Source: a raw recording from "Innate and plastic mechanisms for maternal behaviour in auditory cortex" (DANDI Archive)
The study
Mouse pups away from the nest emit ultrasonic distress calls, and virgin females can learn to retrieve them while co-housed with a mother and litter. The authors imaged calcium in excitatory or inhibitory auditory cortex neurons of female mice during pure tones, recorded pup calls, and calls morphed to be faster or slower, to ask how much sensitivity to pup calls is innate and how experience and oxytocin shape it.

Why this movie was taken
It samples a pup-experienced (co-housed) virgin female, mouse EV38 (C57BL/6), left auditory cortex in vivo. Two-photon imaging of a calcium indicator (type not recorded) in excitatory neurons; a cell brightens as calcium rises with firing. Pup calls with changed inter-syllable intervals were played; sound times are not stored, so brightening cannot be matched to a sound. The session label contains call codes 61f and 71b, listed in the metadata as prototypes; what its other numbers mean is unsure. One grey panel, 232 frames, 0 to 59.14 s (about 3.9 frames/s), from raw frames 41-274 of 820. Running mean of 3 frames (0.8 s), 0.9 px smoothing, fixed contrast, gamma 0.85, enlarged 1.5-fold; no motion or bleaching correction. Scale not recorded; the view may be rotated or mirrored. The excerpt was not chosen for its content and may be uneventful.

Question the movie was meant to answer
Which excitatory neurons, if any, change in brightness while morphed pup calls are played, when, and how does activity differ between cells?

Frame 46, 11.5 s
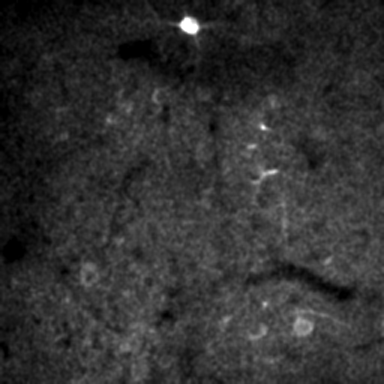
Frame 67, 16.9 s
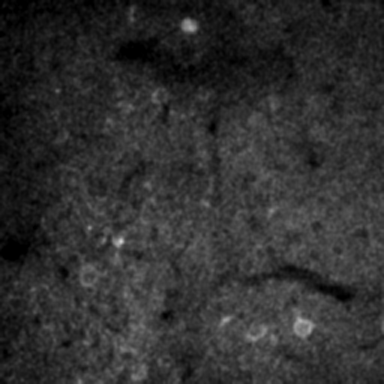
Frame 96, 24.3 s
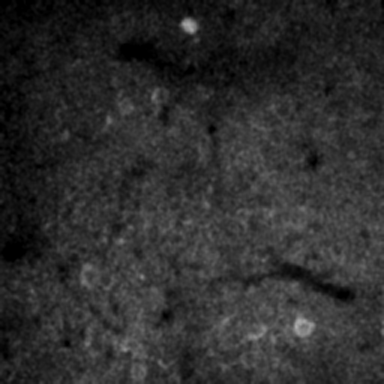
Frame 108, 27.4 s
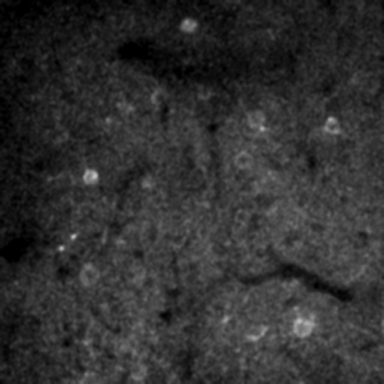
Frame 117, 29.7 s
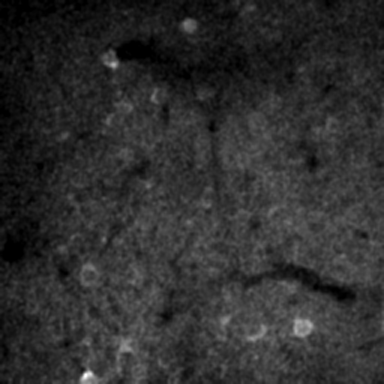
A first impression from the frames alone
One neuron may show a double dissociation: dendrite active without its soma, then soma visible without that dendrite. Seen: at 11.3-12.3 s the fork, a downward process and nearby short pieces light strongly in still tissue, with no ring where the parent soma later appears and none as the fork fades at 13.3 s. At 26.9-27.4 s the soma shows as a dim ring while the fork is dark, although the cells below the lower vessel keep their usual layout. A faint arc of the fork is back by 49.4 s and it saturates by 50.9 s; the soma only climbs from 52.2 s, after the fork has peaked. The soma is also visible at 59.1 s, when the landmarks again resemble the start, so it probably lies close to the reference plane. This makes 'soma simply out of plane' at 11.5 s less comfortable than the summary allowed. Known: back-propagating spikes normally load soma and dendrites together. Inference: a local dendritic calcium event, perhaps converting to somatic firing only in the second episode. Small axial shifts, a slight shift near 26 s, or a different parent cell remain serious alternatives.

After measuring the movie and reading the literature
Two overlapping neurons, not one split neuron
A bright forked dendrite and the nearby cell body do light up at different times, but their shapes, their timing and a second recording of the same spot indicate that they most likely belong to two different overlapping neurons.

The one decisive test, tracing the fork to its cell body in a z-stack, cannot be run here, so which cell it belongs to is inferred. What follows concerns one pair of structures in one mouse.

The first reader saw a forked dendrite flash without its supposed cell body, and later the cell body without the fork. That separation in time is real. Over two recordings, 3 of 4 large fork events lacked a soma response and 2 of 3 soma events, one of them weak, lacked the fork. In the first event the fork rises about 800 units and the soma does not (-19). The reader thought the soma was not visible then; in fact its faint ring is there at normal contrast (167 against 132-193 in quiet periods), with the tissue at its usual depth. Taken alone, this would strengthen the idea of a local dendritic event.

Shape and a second recording speak against it. In both fork events a long downward process lights at x=285. When the soma fires strongly, a parallel one lights at x=277 and the first is not raised. The soma also has its own stalk, which crosses the fork centre in another direction. Late in that firing the fork's side arms are at baseline while the soma is 58-153 SD up. Back-propagating spikes normally load dendrites this near the soma (established knowledge).

The tone movie shows the same field. There the soma cap fires once with the fork flat, and the fork fires twice with the cap flat but visible at resting contrast. The fork's junction is displaced there, as in depth-shifted frames of the main movie, which would fit an oblique trunk (inference).

Some measurements point the other way. The right arm is 2.7 SD up at the soma's peak, and the stalk 2.2 SD up in the first fork event. The fork and soma maps share some pattern (r=0.43) and one unmixed component is hybrid. The negative arm-soma correlations partly reflect a decaying tail. Depth was less constant in one tone event.

The order 'dendrite first, soma second' at 50-52 s is unsafe, because the tissue moved up to 5 pixels and changed depth until frame 201. Cause and effect were not tested.

Two overlapping neurons is the best explanation, 93% likely. False transients from neighbouring dendrites are described in print (PMC8815790), and independent layer 2/3 dendritic events are reported as very rare (PMC6821494). The source paper could not be opened. The result is ordinary, and useful as a caution when outlining cells.

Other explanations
1. One neuron with a local dendritic calcium event, 0.05. For: the fork lies within one to two soma widths; in event 1 the soma is in plane and silent; fork signal is seen before soma signal in event 2; stalk +2.2 SD in event 1. Against: separate parallel downward processes, arms at baseline during strong soma firing, independence in a second movie.
2. Soma out of the focal plane in event 1, about 0.01. Against: ring contrast and landmarks are normal. Depth change does remain a confound for the onset order in event 2.
3. Artefact of registration, averaging or display, under 0.01 for the fork itself. Against: the same tree recurs in 2 of 2 main events and 2 of 2 large tone events.
4. Fork drives the soma in event 2: untested. Other nearby somata also brighten in the following seconds, so a shared active period would suffice (inferred).

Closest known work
Nearest: PMC8815790 (opened by passages). It states that axons, dendrites and cells next to or above a neuron give false transients, shows one from a dendrite whose shape does not match the neuron, and separates them with NMF. Same: mechanism and footprint test. Differs: automatic decontamination, other recordings. Left as new: nothing beyond one more example in this dataset.

PMC6821494 (opened by passages): most dendritic transients coincide with soma or trunk events; almost no independent activity in layer 2/3 dendrites, a low rate in layer 5 tufts. Differs: motor cortex, dendrites imaged with their own soma or trunk.

PMC6974354 (opened by passages): layer 5 soma, trunk and tuft; mentions overlapping dendrites of other neurons and movement as sources of apparent local signals. Differs: visual cortex, known parent cells, red marker for motion.

PMC6664352 (found in a check, not opened): review on interpreting somatic and dendritic calcium signals.

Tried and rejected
Hidden soma response in event 1: none (-19 units). Focus change in event 1: none. Fork arms in the soma's strong event: at baseline from frame 217, apart from +2.7 SD in the right arm at 213-215. Depth change as the reason the arms fade: landmark correlation between blocks 203-206 and 213-215 is 0.79, close to adjacent quiet 3-frame blocks (0.80-0.81), and at 226-230, back near the reference plane (0.91), the arms are still at baseline with the soma +1039. rec_15980573 as a replicate: different field, correlation 0.06. ROI at x242,y160 in the tone movie: mostly misses the soma, so the cap at x245,y152 was used. Brief tone-movie flashes near the fork (frames 165, 183, 203) are a short separate piece without the arms and were not counted. Not available: raw unclipped frames, z-stack, sound times.

Processing: the 3-frame mean can shift or blur onsets by one frame, clipping hides peak amplitudes, single-plane imaging superimposes neurites at nearby depths, and the excerpt limits the event count. The first two cannot create the branching shapes; superposition is the explanation offered.

